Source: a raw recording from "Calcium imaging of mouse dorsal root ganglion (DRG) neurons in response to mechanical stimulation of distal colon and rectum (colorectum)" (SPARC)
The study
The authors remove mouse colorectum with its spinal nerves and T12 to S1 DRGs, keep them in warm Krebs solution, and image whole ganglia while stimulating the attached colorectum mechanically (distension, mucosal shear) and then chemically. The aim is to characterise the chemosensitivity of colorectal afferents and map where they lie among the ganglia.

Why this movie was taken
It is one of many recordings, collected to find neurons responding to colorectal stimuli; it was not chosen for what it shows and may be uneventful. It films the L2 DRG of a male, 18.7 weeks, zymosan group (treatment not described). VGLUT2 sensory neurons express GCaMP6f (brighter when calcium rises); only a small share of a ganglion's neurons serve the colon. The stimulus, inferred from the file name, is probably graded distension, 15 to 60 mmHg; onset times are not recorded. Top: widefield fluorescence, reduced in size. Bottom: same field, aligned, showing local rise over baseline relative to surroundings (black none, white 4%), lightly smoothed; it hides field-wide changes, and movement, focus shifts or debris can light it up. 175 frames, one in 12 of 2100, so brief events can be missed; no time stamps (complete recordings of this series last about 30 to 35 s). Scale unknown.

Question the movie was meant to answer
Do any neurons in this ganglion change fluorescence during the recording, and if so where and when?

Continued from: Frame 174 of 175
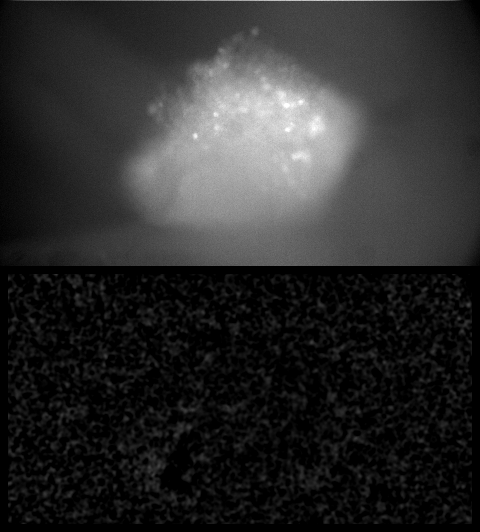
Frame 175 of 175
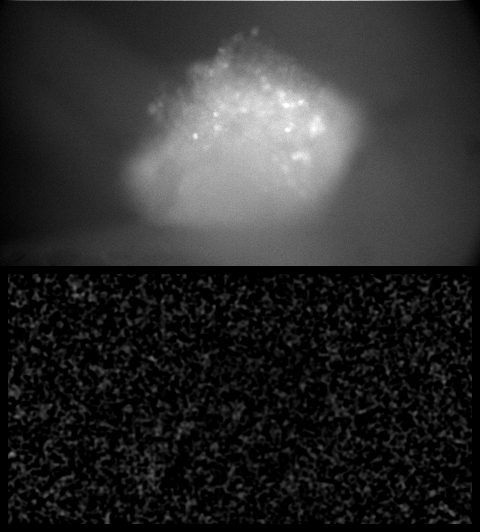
The L2 neurons end the recording as they began, with no soma-filling calcium rise. The brightest somata keep their glow and positions, and no new soma-sized spot stands above the grain, which is stronger across the whole field, including where there is no tissue. That makes it noise and not calcium, so the apparent weakening of the flank rise and its dark strip, both still faintly traceable, cannot be read as the edge relaxing.

Across the movie, the clearest change was mechanical: the ganglion was displaced four times, further each time, at regular intervals, and the edge near the flank alternated between opposite states, partly in step with it. The shifts probably mark four rising distension steps, so the colon was most likely stretched, and no resolved soma brightened with any of them. Either few or none of the visible cells serve the stretched colorectum, or their responses were too weak, brief or deep to detect. Tracing elsewhere places colorectal afferents mainly in T13 to L1 and L5 to S1 [PMC6513768], so a quiet L2 is unsurprising, but this is not evidence that L2 lacks them. The brief rise at frame 157 followed the last step and remains unconfirmed.

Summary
Sensory neurons in the L2 ganglion send axons to the periphery and the spinal cord. In colonic afferents, wall stretch evokes spikes that, on invading the soma, let calcium in and brighten GCaMP6f. Here the resolved somata stayed at rest, and none visibly filled with calcium. What changed was mechanical. The whole ganglion was displaced four times, at frames 29 to 53, 62 to 85, 94 to 118 and 126 to 151. Assuming 30 to 35 s in total, each shift lasted 4 to 5 s and began about 6 s after the last. The displacement grew each time, roughly 1 : 2 : 5 : 7, from under a tenth to about half of a soma's width. Published experiments with this preparation used 5 s steps of 15, 30, 45 and 60 mmHg [PMC6513768], so the shifts probably mark those steps. An edge near one flank also swung between bright-strip and dark-strip states, as a fold or overlying layer might, partly with the shifts and partly on its own. Crescents seen during the shifts are specks on the optics; an L6 ganglion from another animal shows the same ones.

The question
No neuron can be confirmed as responding, although fluorescence changed in places. The probable pressure steps give times to test, and no resolved soma brightened with them. The same search finds somata responding in an L6 distension recording, and an L1 recording shows compact somata brightening in the third and fourth step windows. The strongest candidate here is a compact rise of about 2% among marginal somata at frames 156 to 158; it follows the last step by about a second and is briefer than a usual somatic transient. Weaker ones are the mid-ganglion spot (frames 38 to 61, again about 119 to 129), which does not follow the steps and overlaps a fixed speck, and the rise toward the opposite flank (frames 86 to about 107), which begins as the ganglion returns from the second shift. The flank edge (frames 1, 37, 95 and 134) and the crescents (frame 134) fit movement better. Deep, weak or brief responses could be missed, so L2 may still contain colonic afferents, though tracing elsewhere places them mainly in T13 to L1 and L5 to S1 [PMC6513768].

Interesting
1. The ganglion's displacement may record the stimulus. Its four shifts grow here, in a probable distension recording, whereas the same ganglion makes four small, nearly equal shifts during mucosal shear, and L6 and S1 distension recordings shift in nearly the same windows. The timing is well supported; that colonic pressure pulls through the nerve is probable but not shown. Synchronised pressure traces, with sham inflation and a slackened nerve, would test it.

2. The flank edge is only partly tied to the pull. It moves before the first shift, stays mostly in its dark-strip state during the second and third, and shows the bright strip soon after each release. A loose capsule or nerve strand, fluid flow or colonic contractions could drive the rest; this is a guess. Perfusion could be paused, the nerve pinned, or gut muscle relaxed.

3. A few somata, several clustered toward one flank, are much brighter yet steady. They may express more indicator, lie in better focus, or have raised resting calcium from injury. The difference is clear; its cause is not. Focal stacks, a calcium-insensitive reference signal, high potassium and a viability dye could separate these.

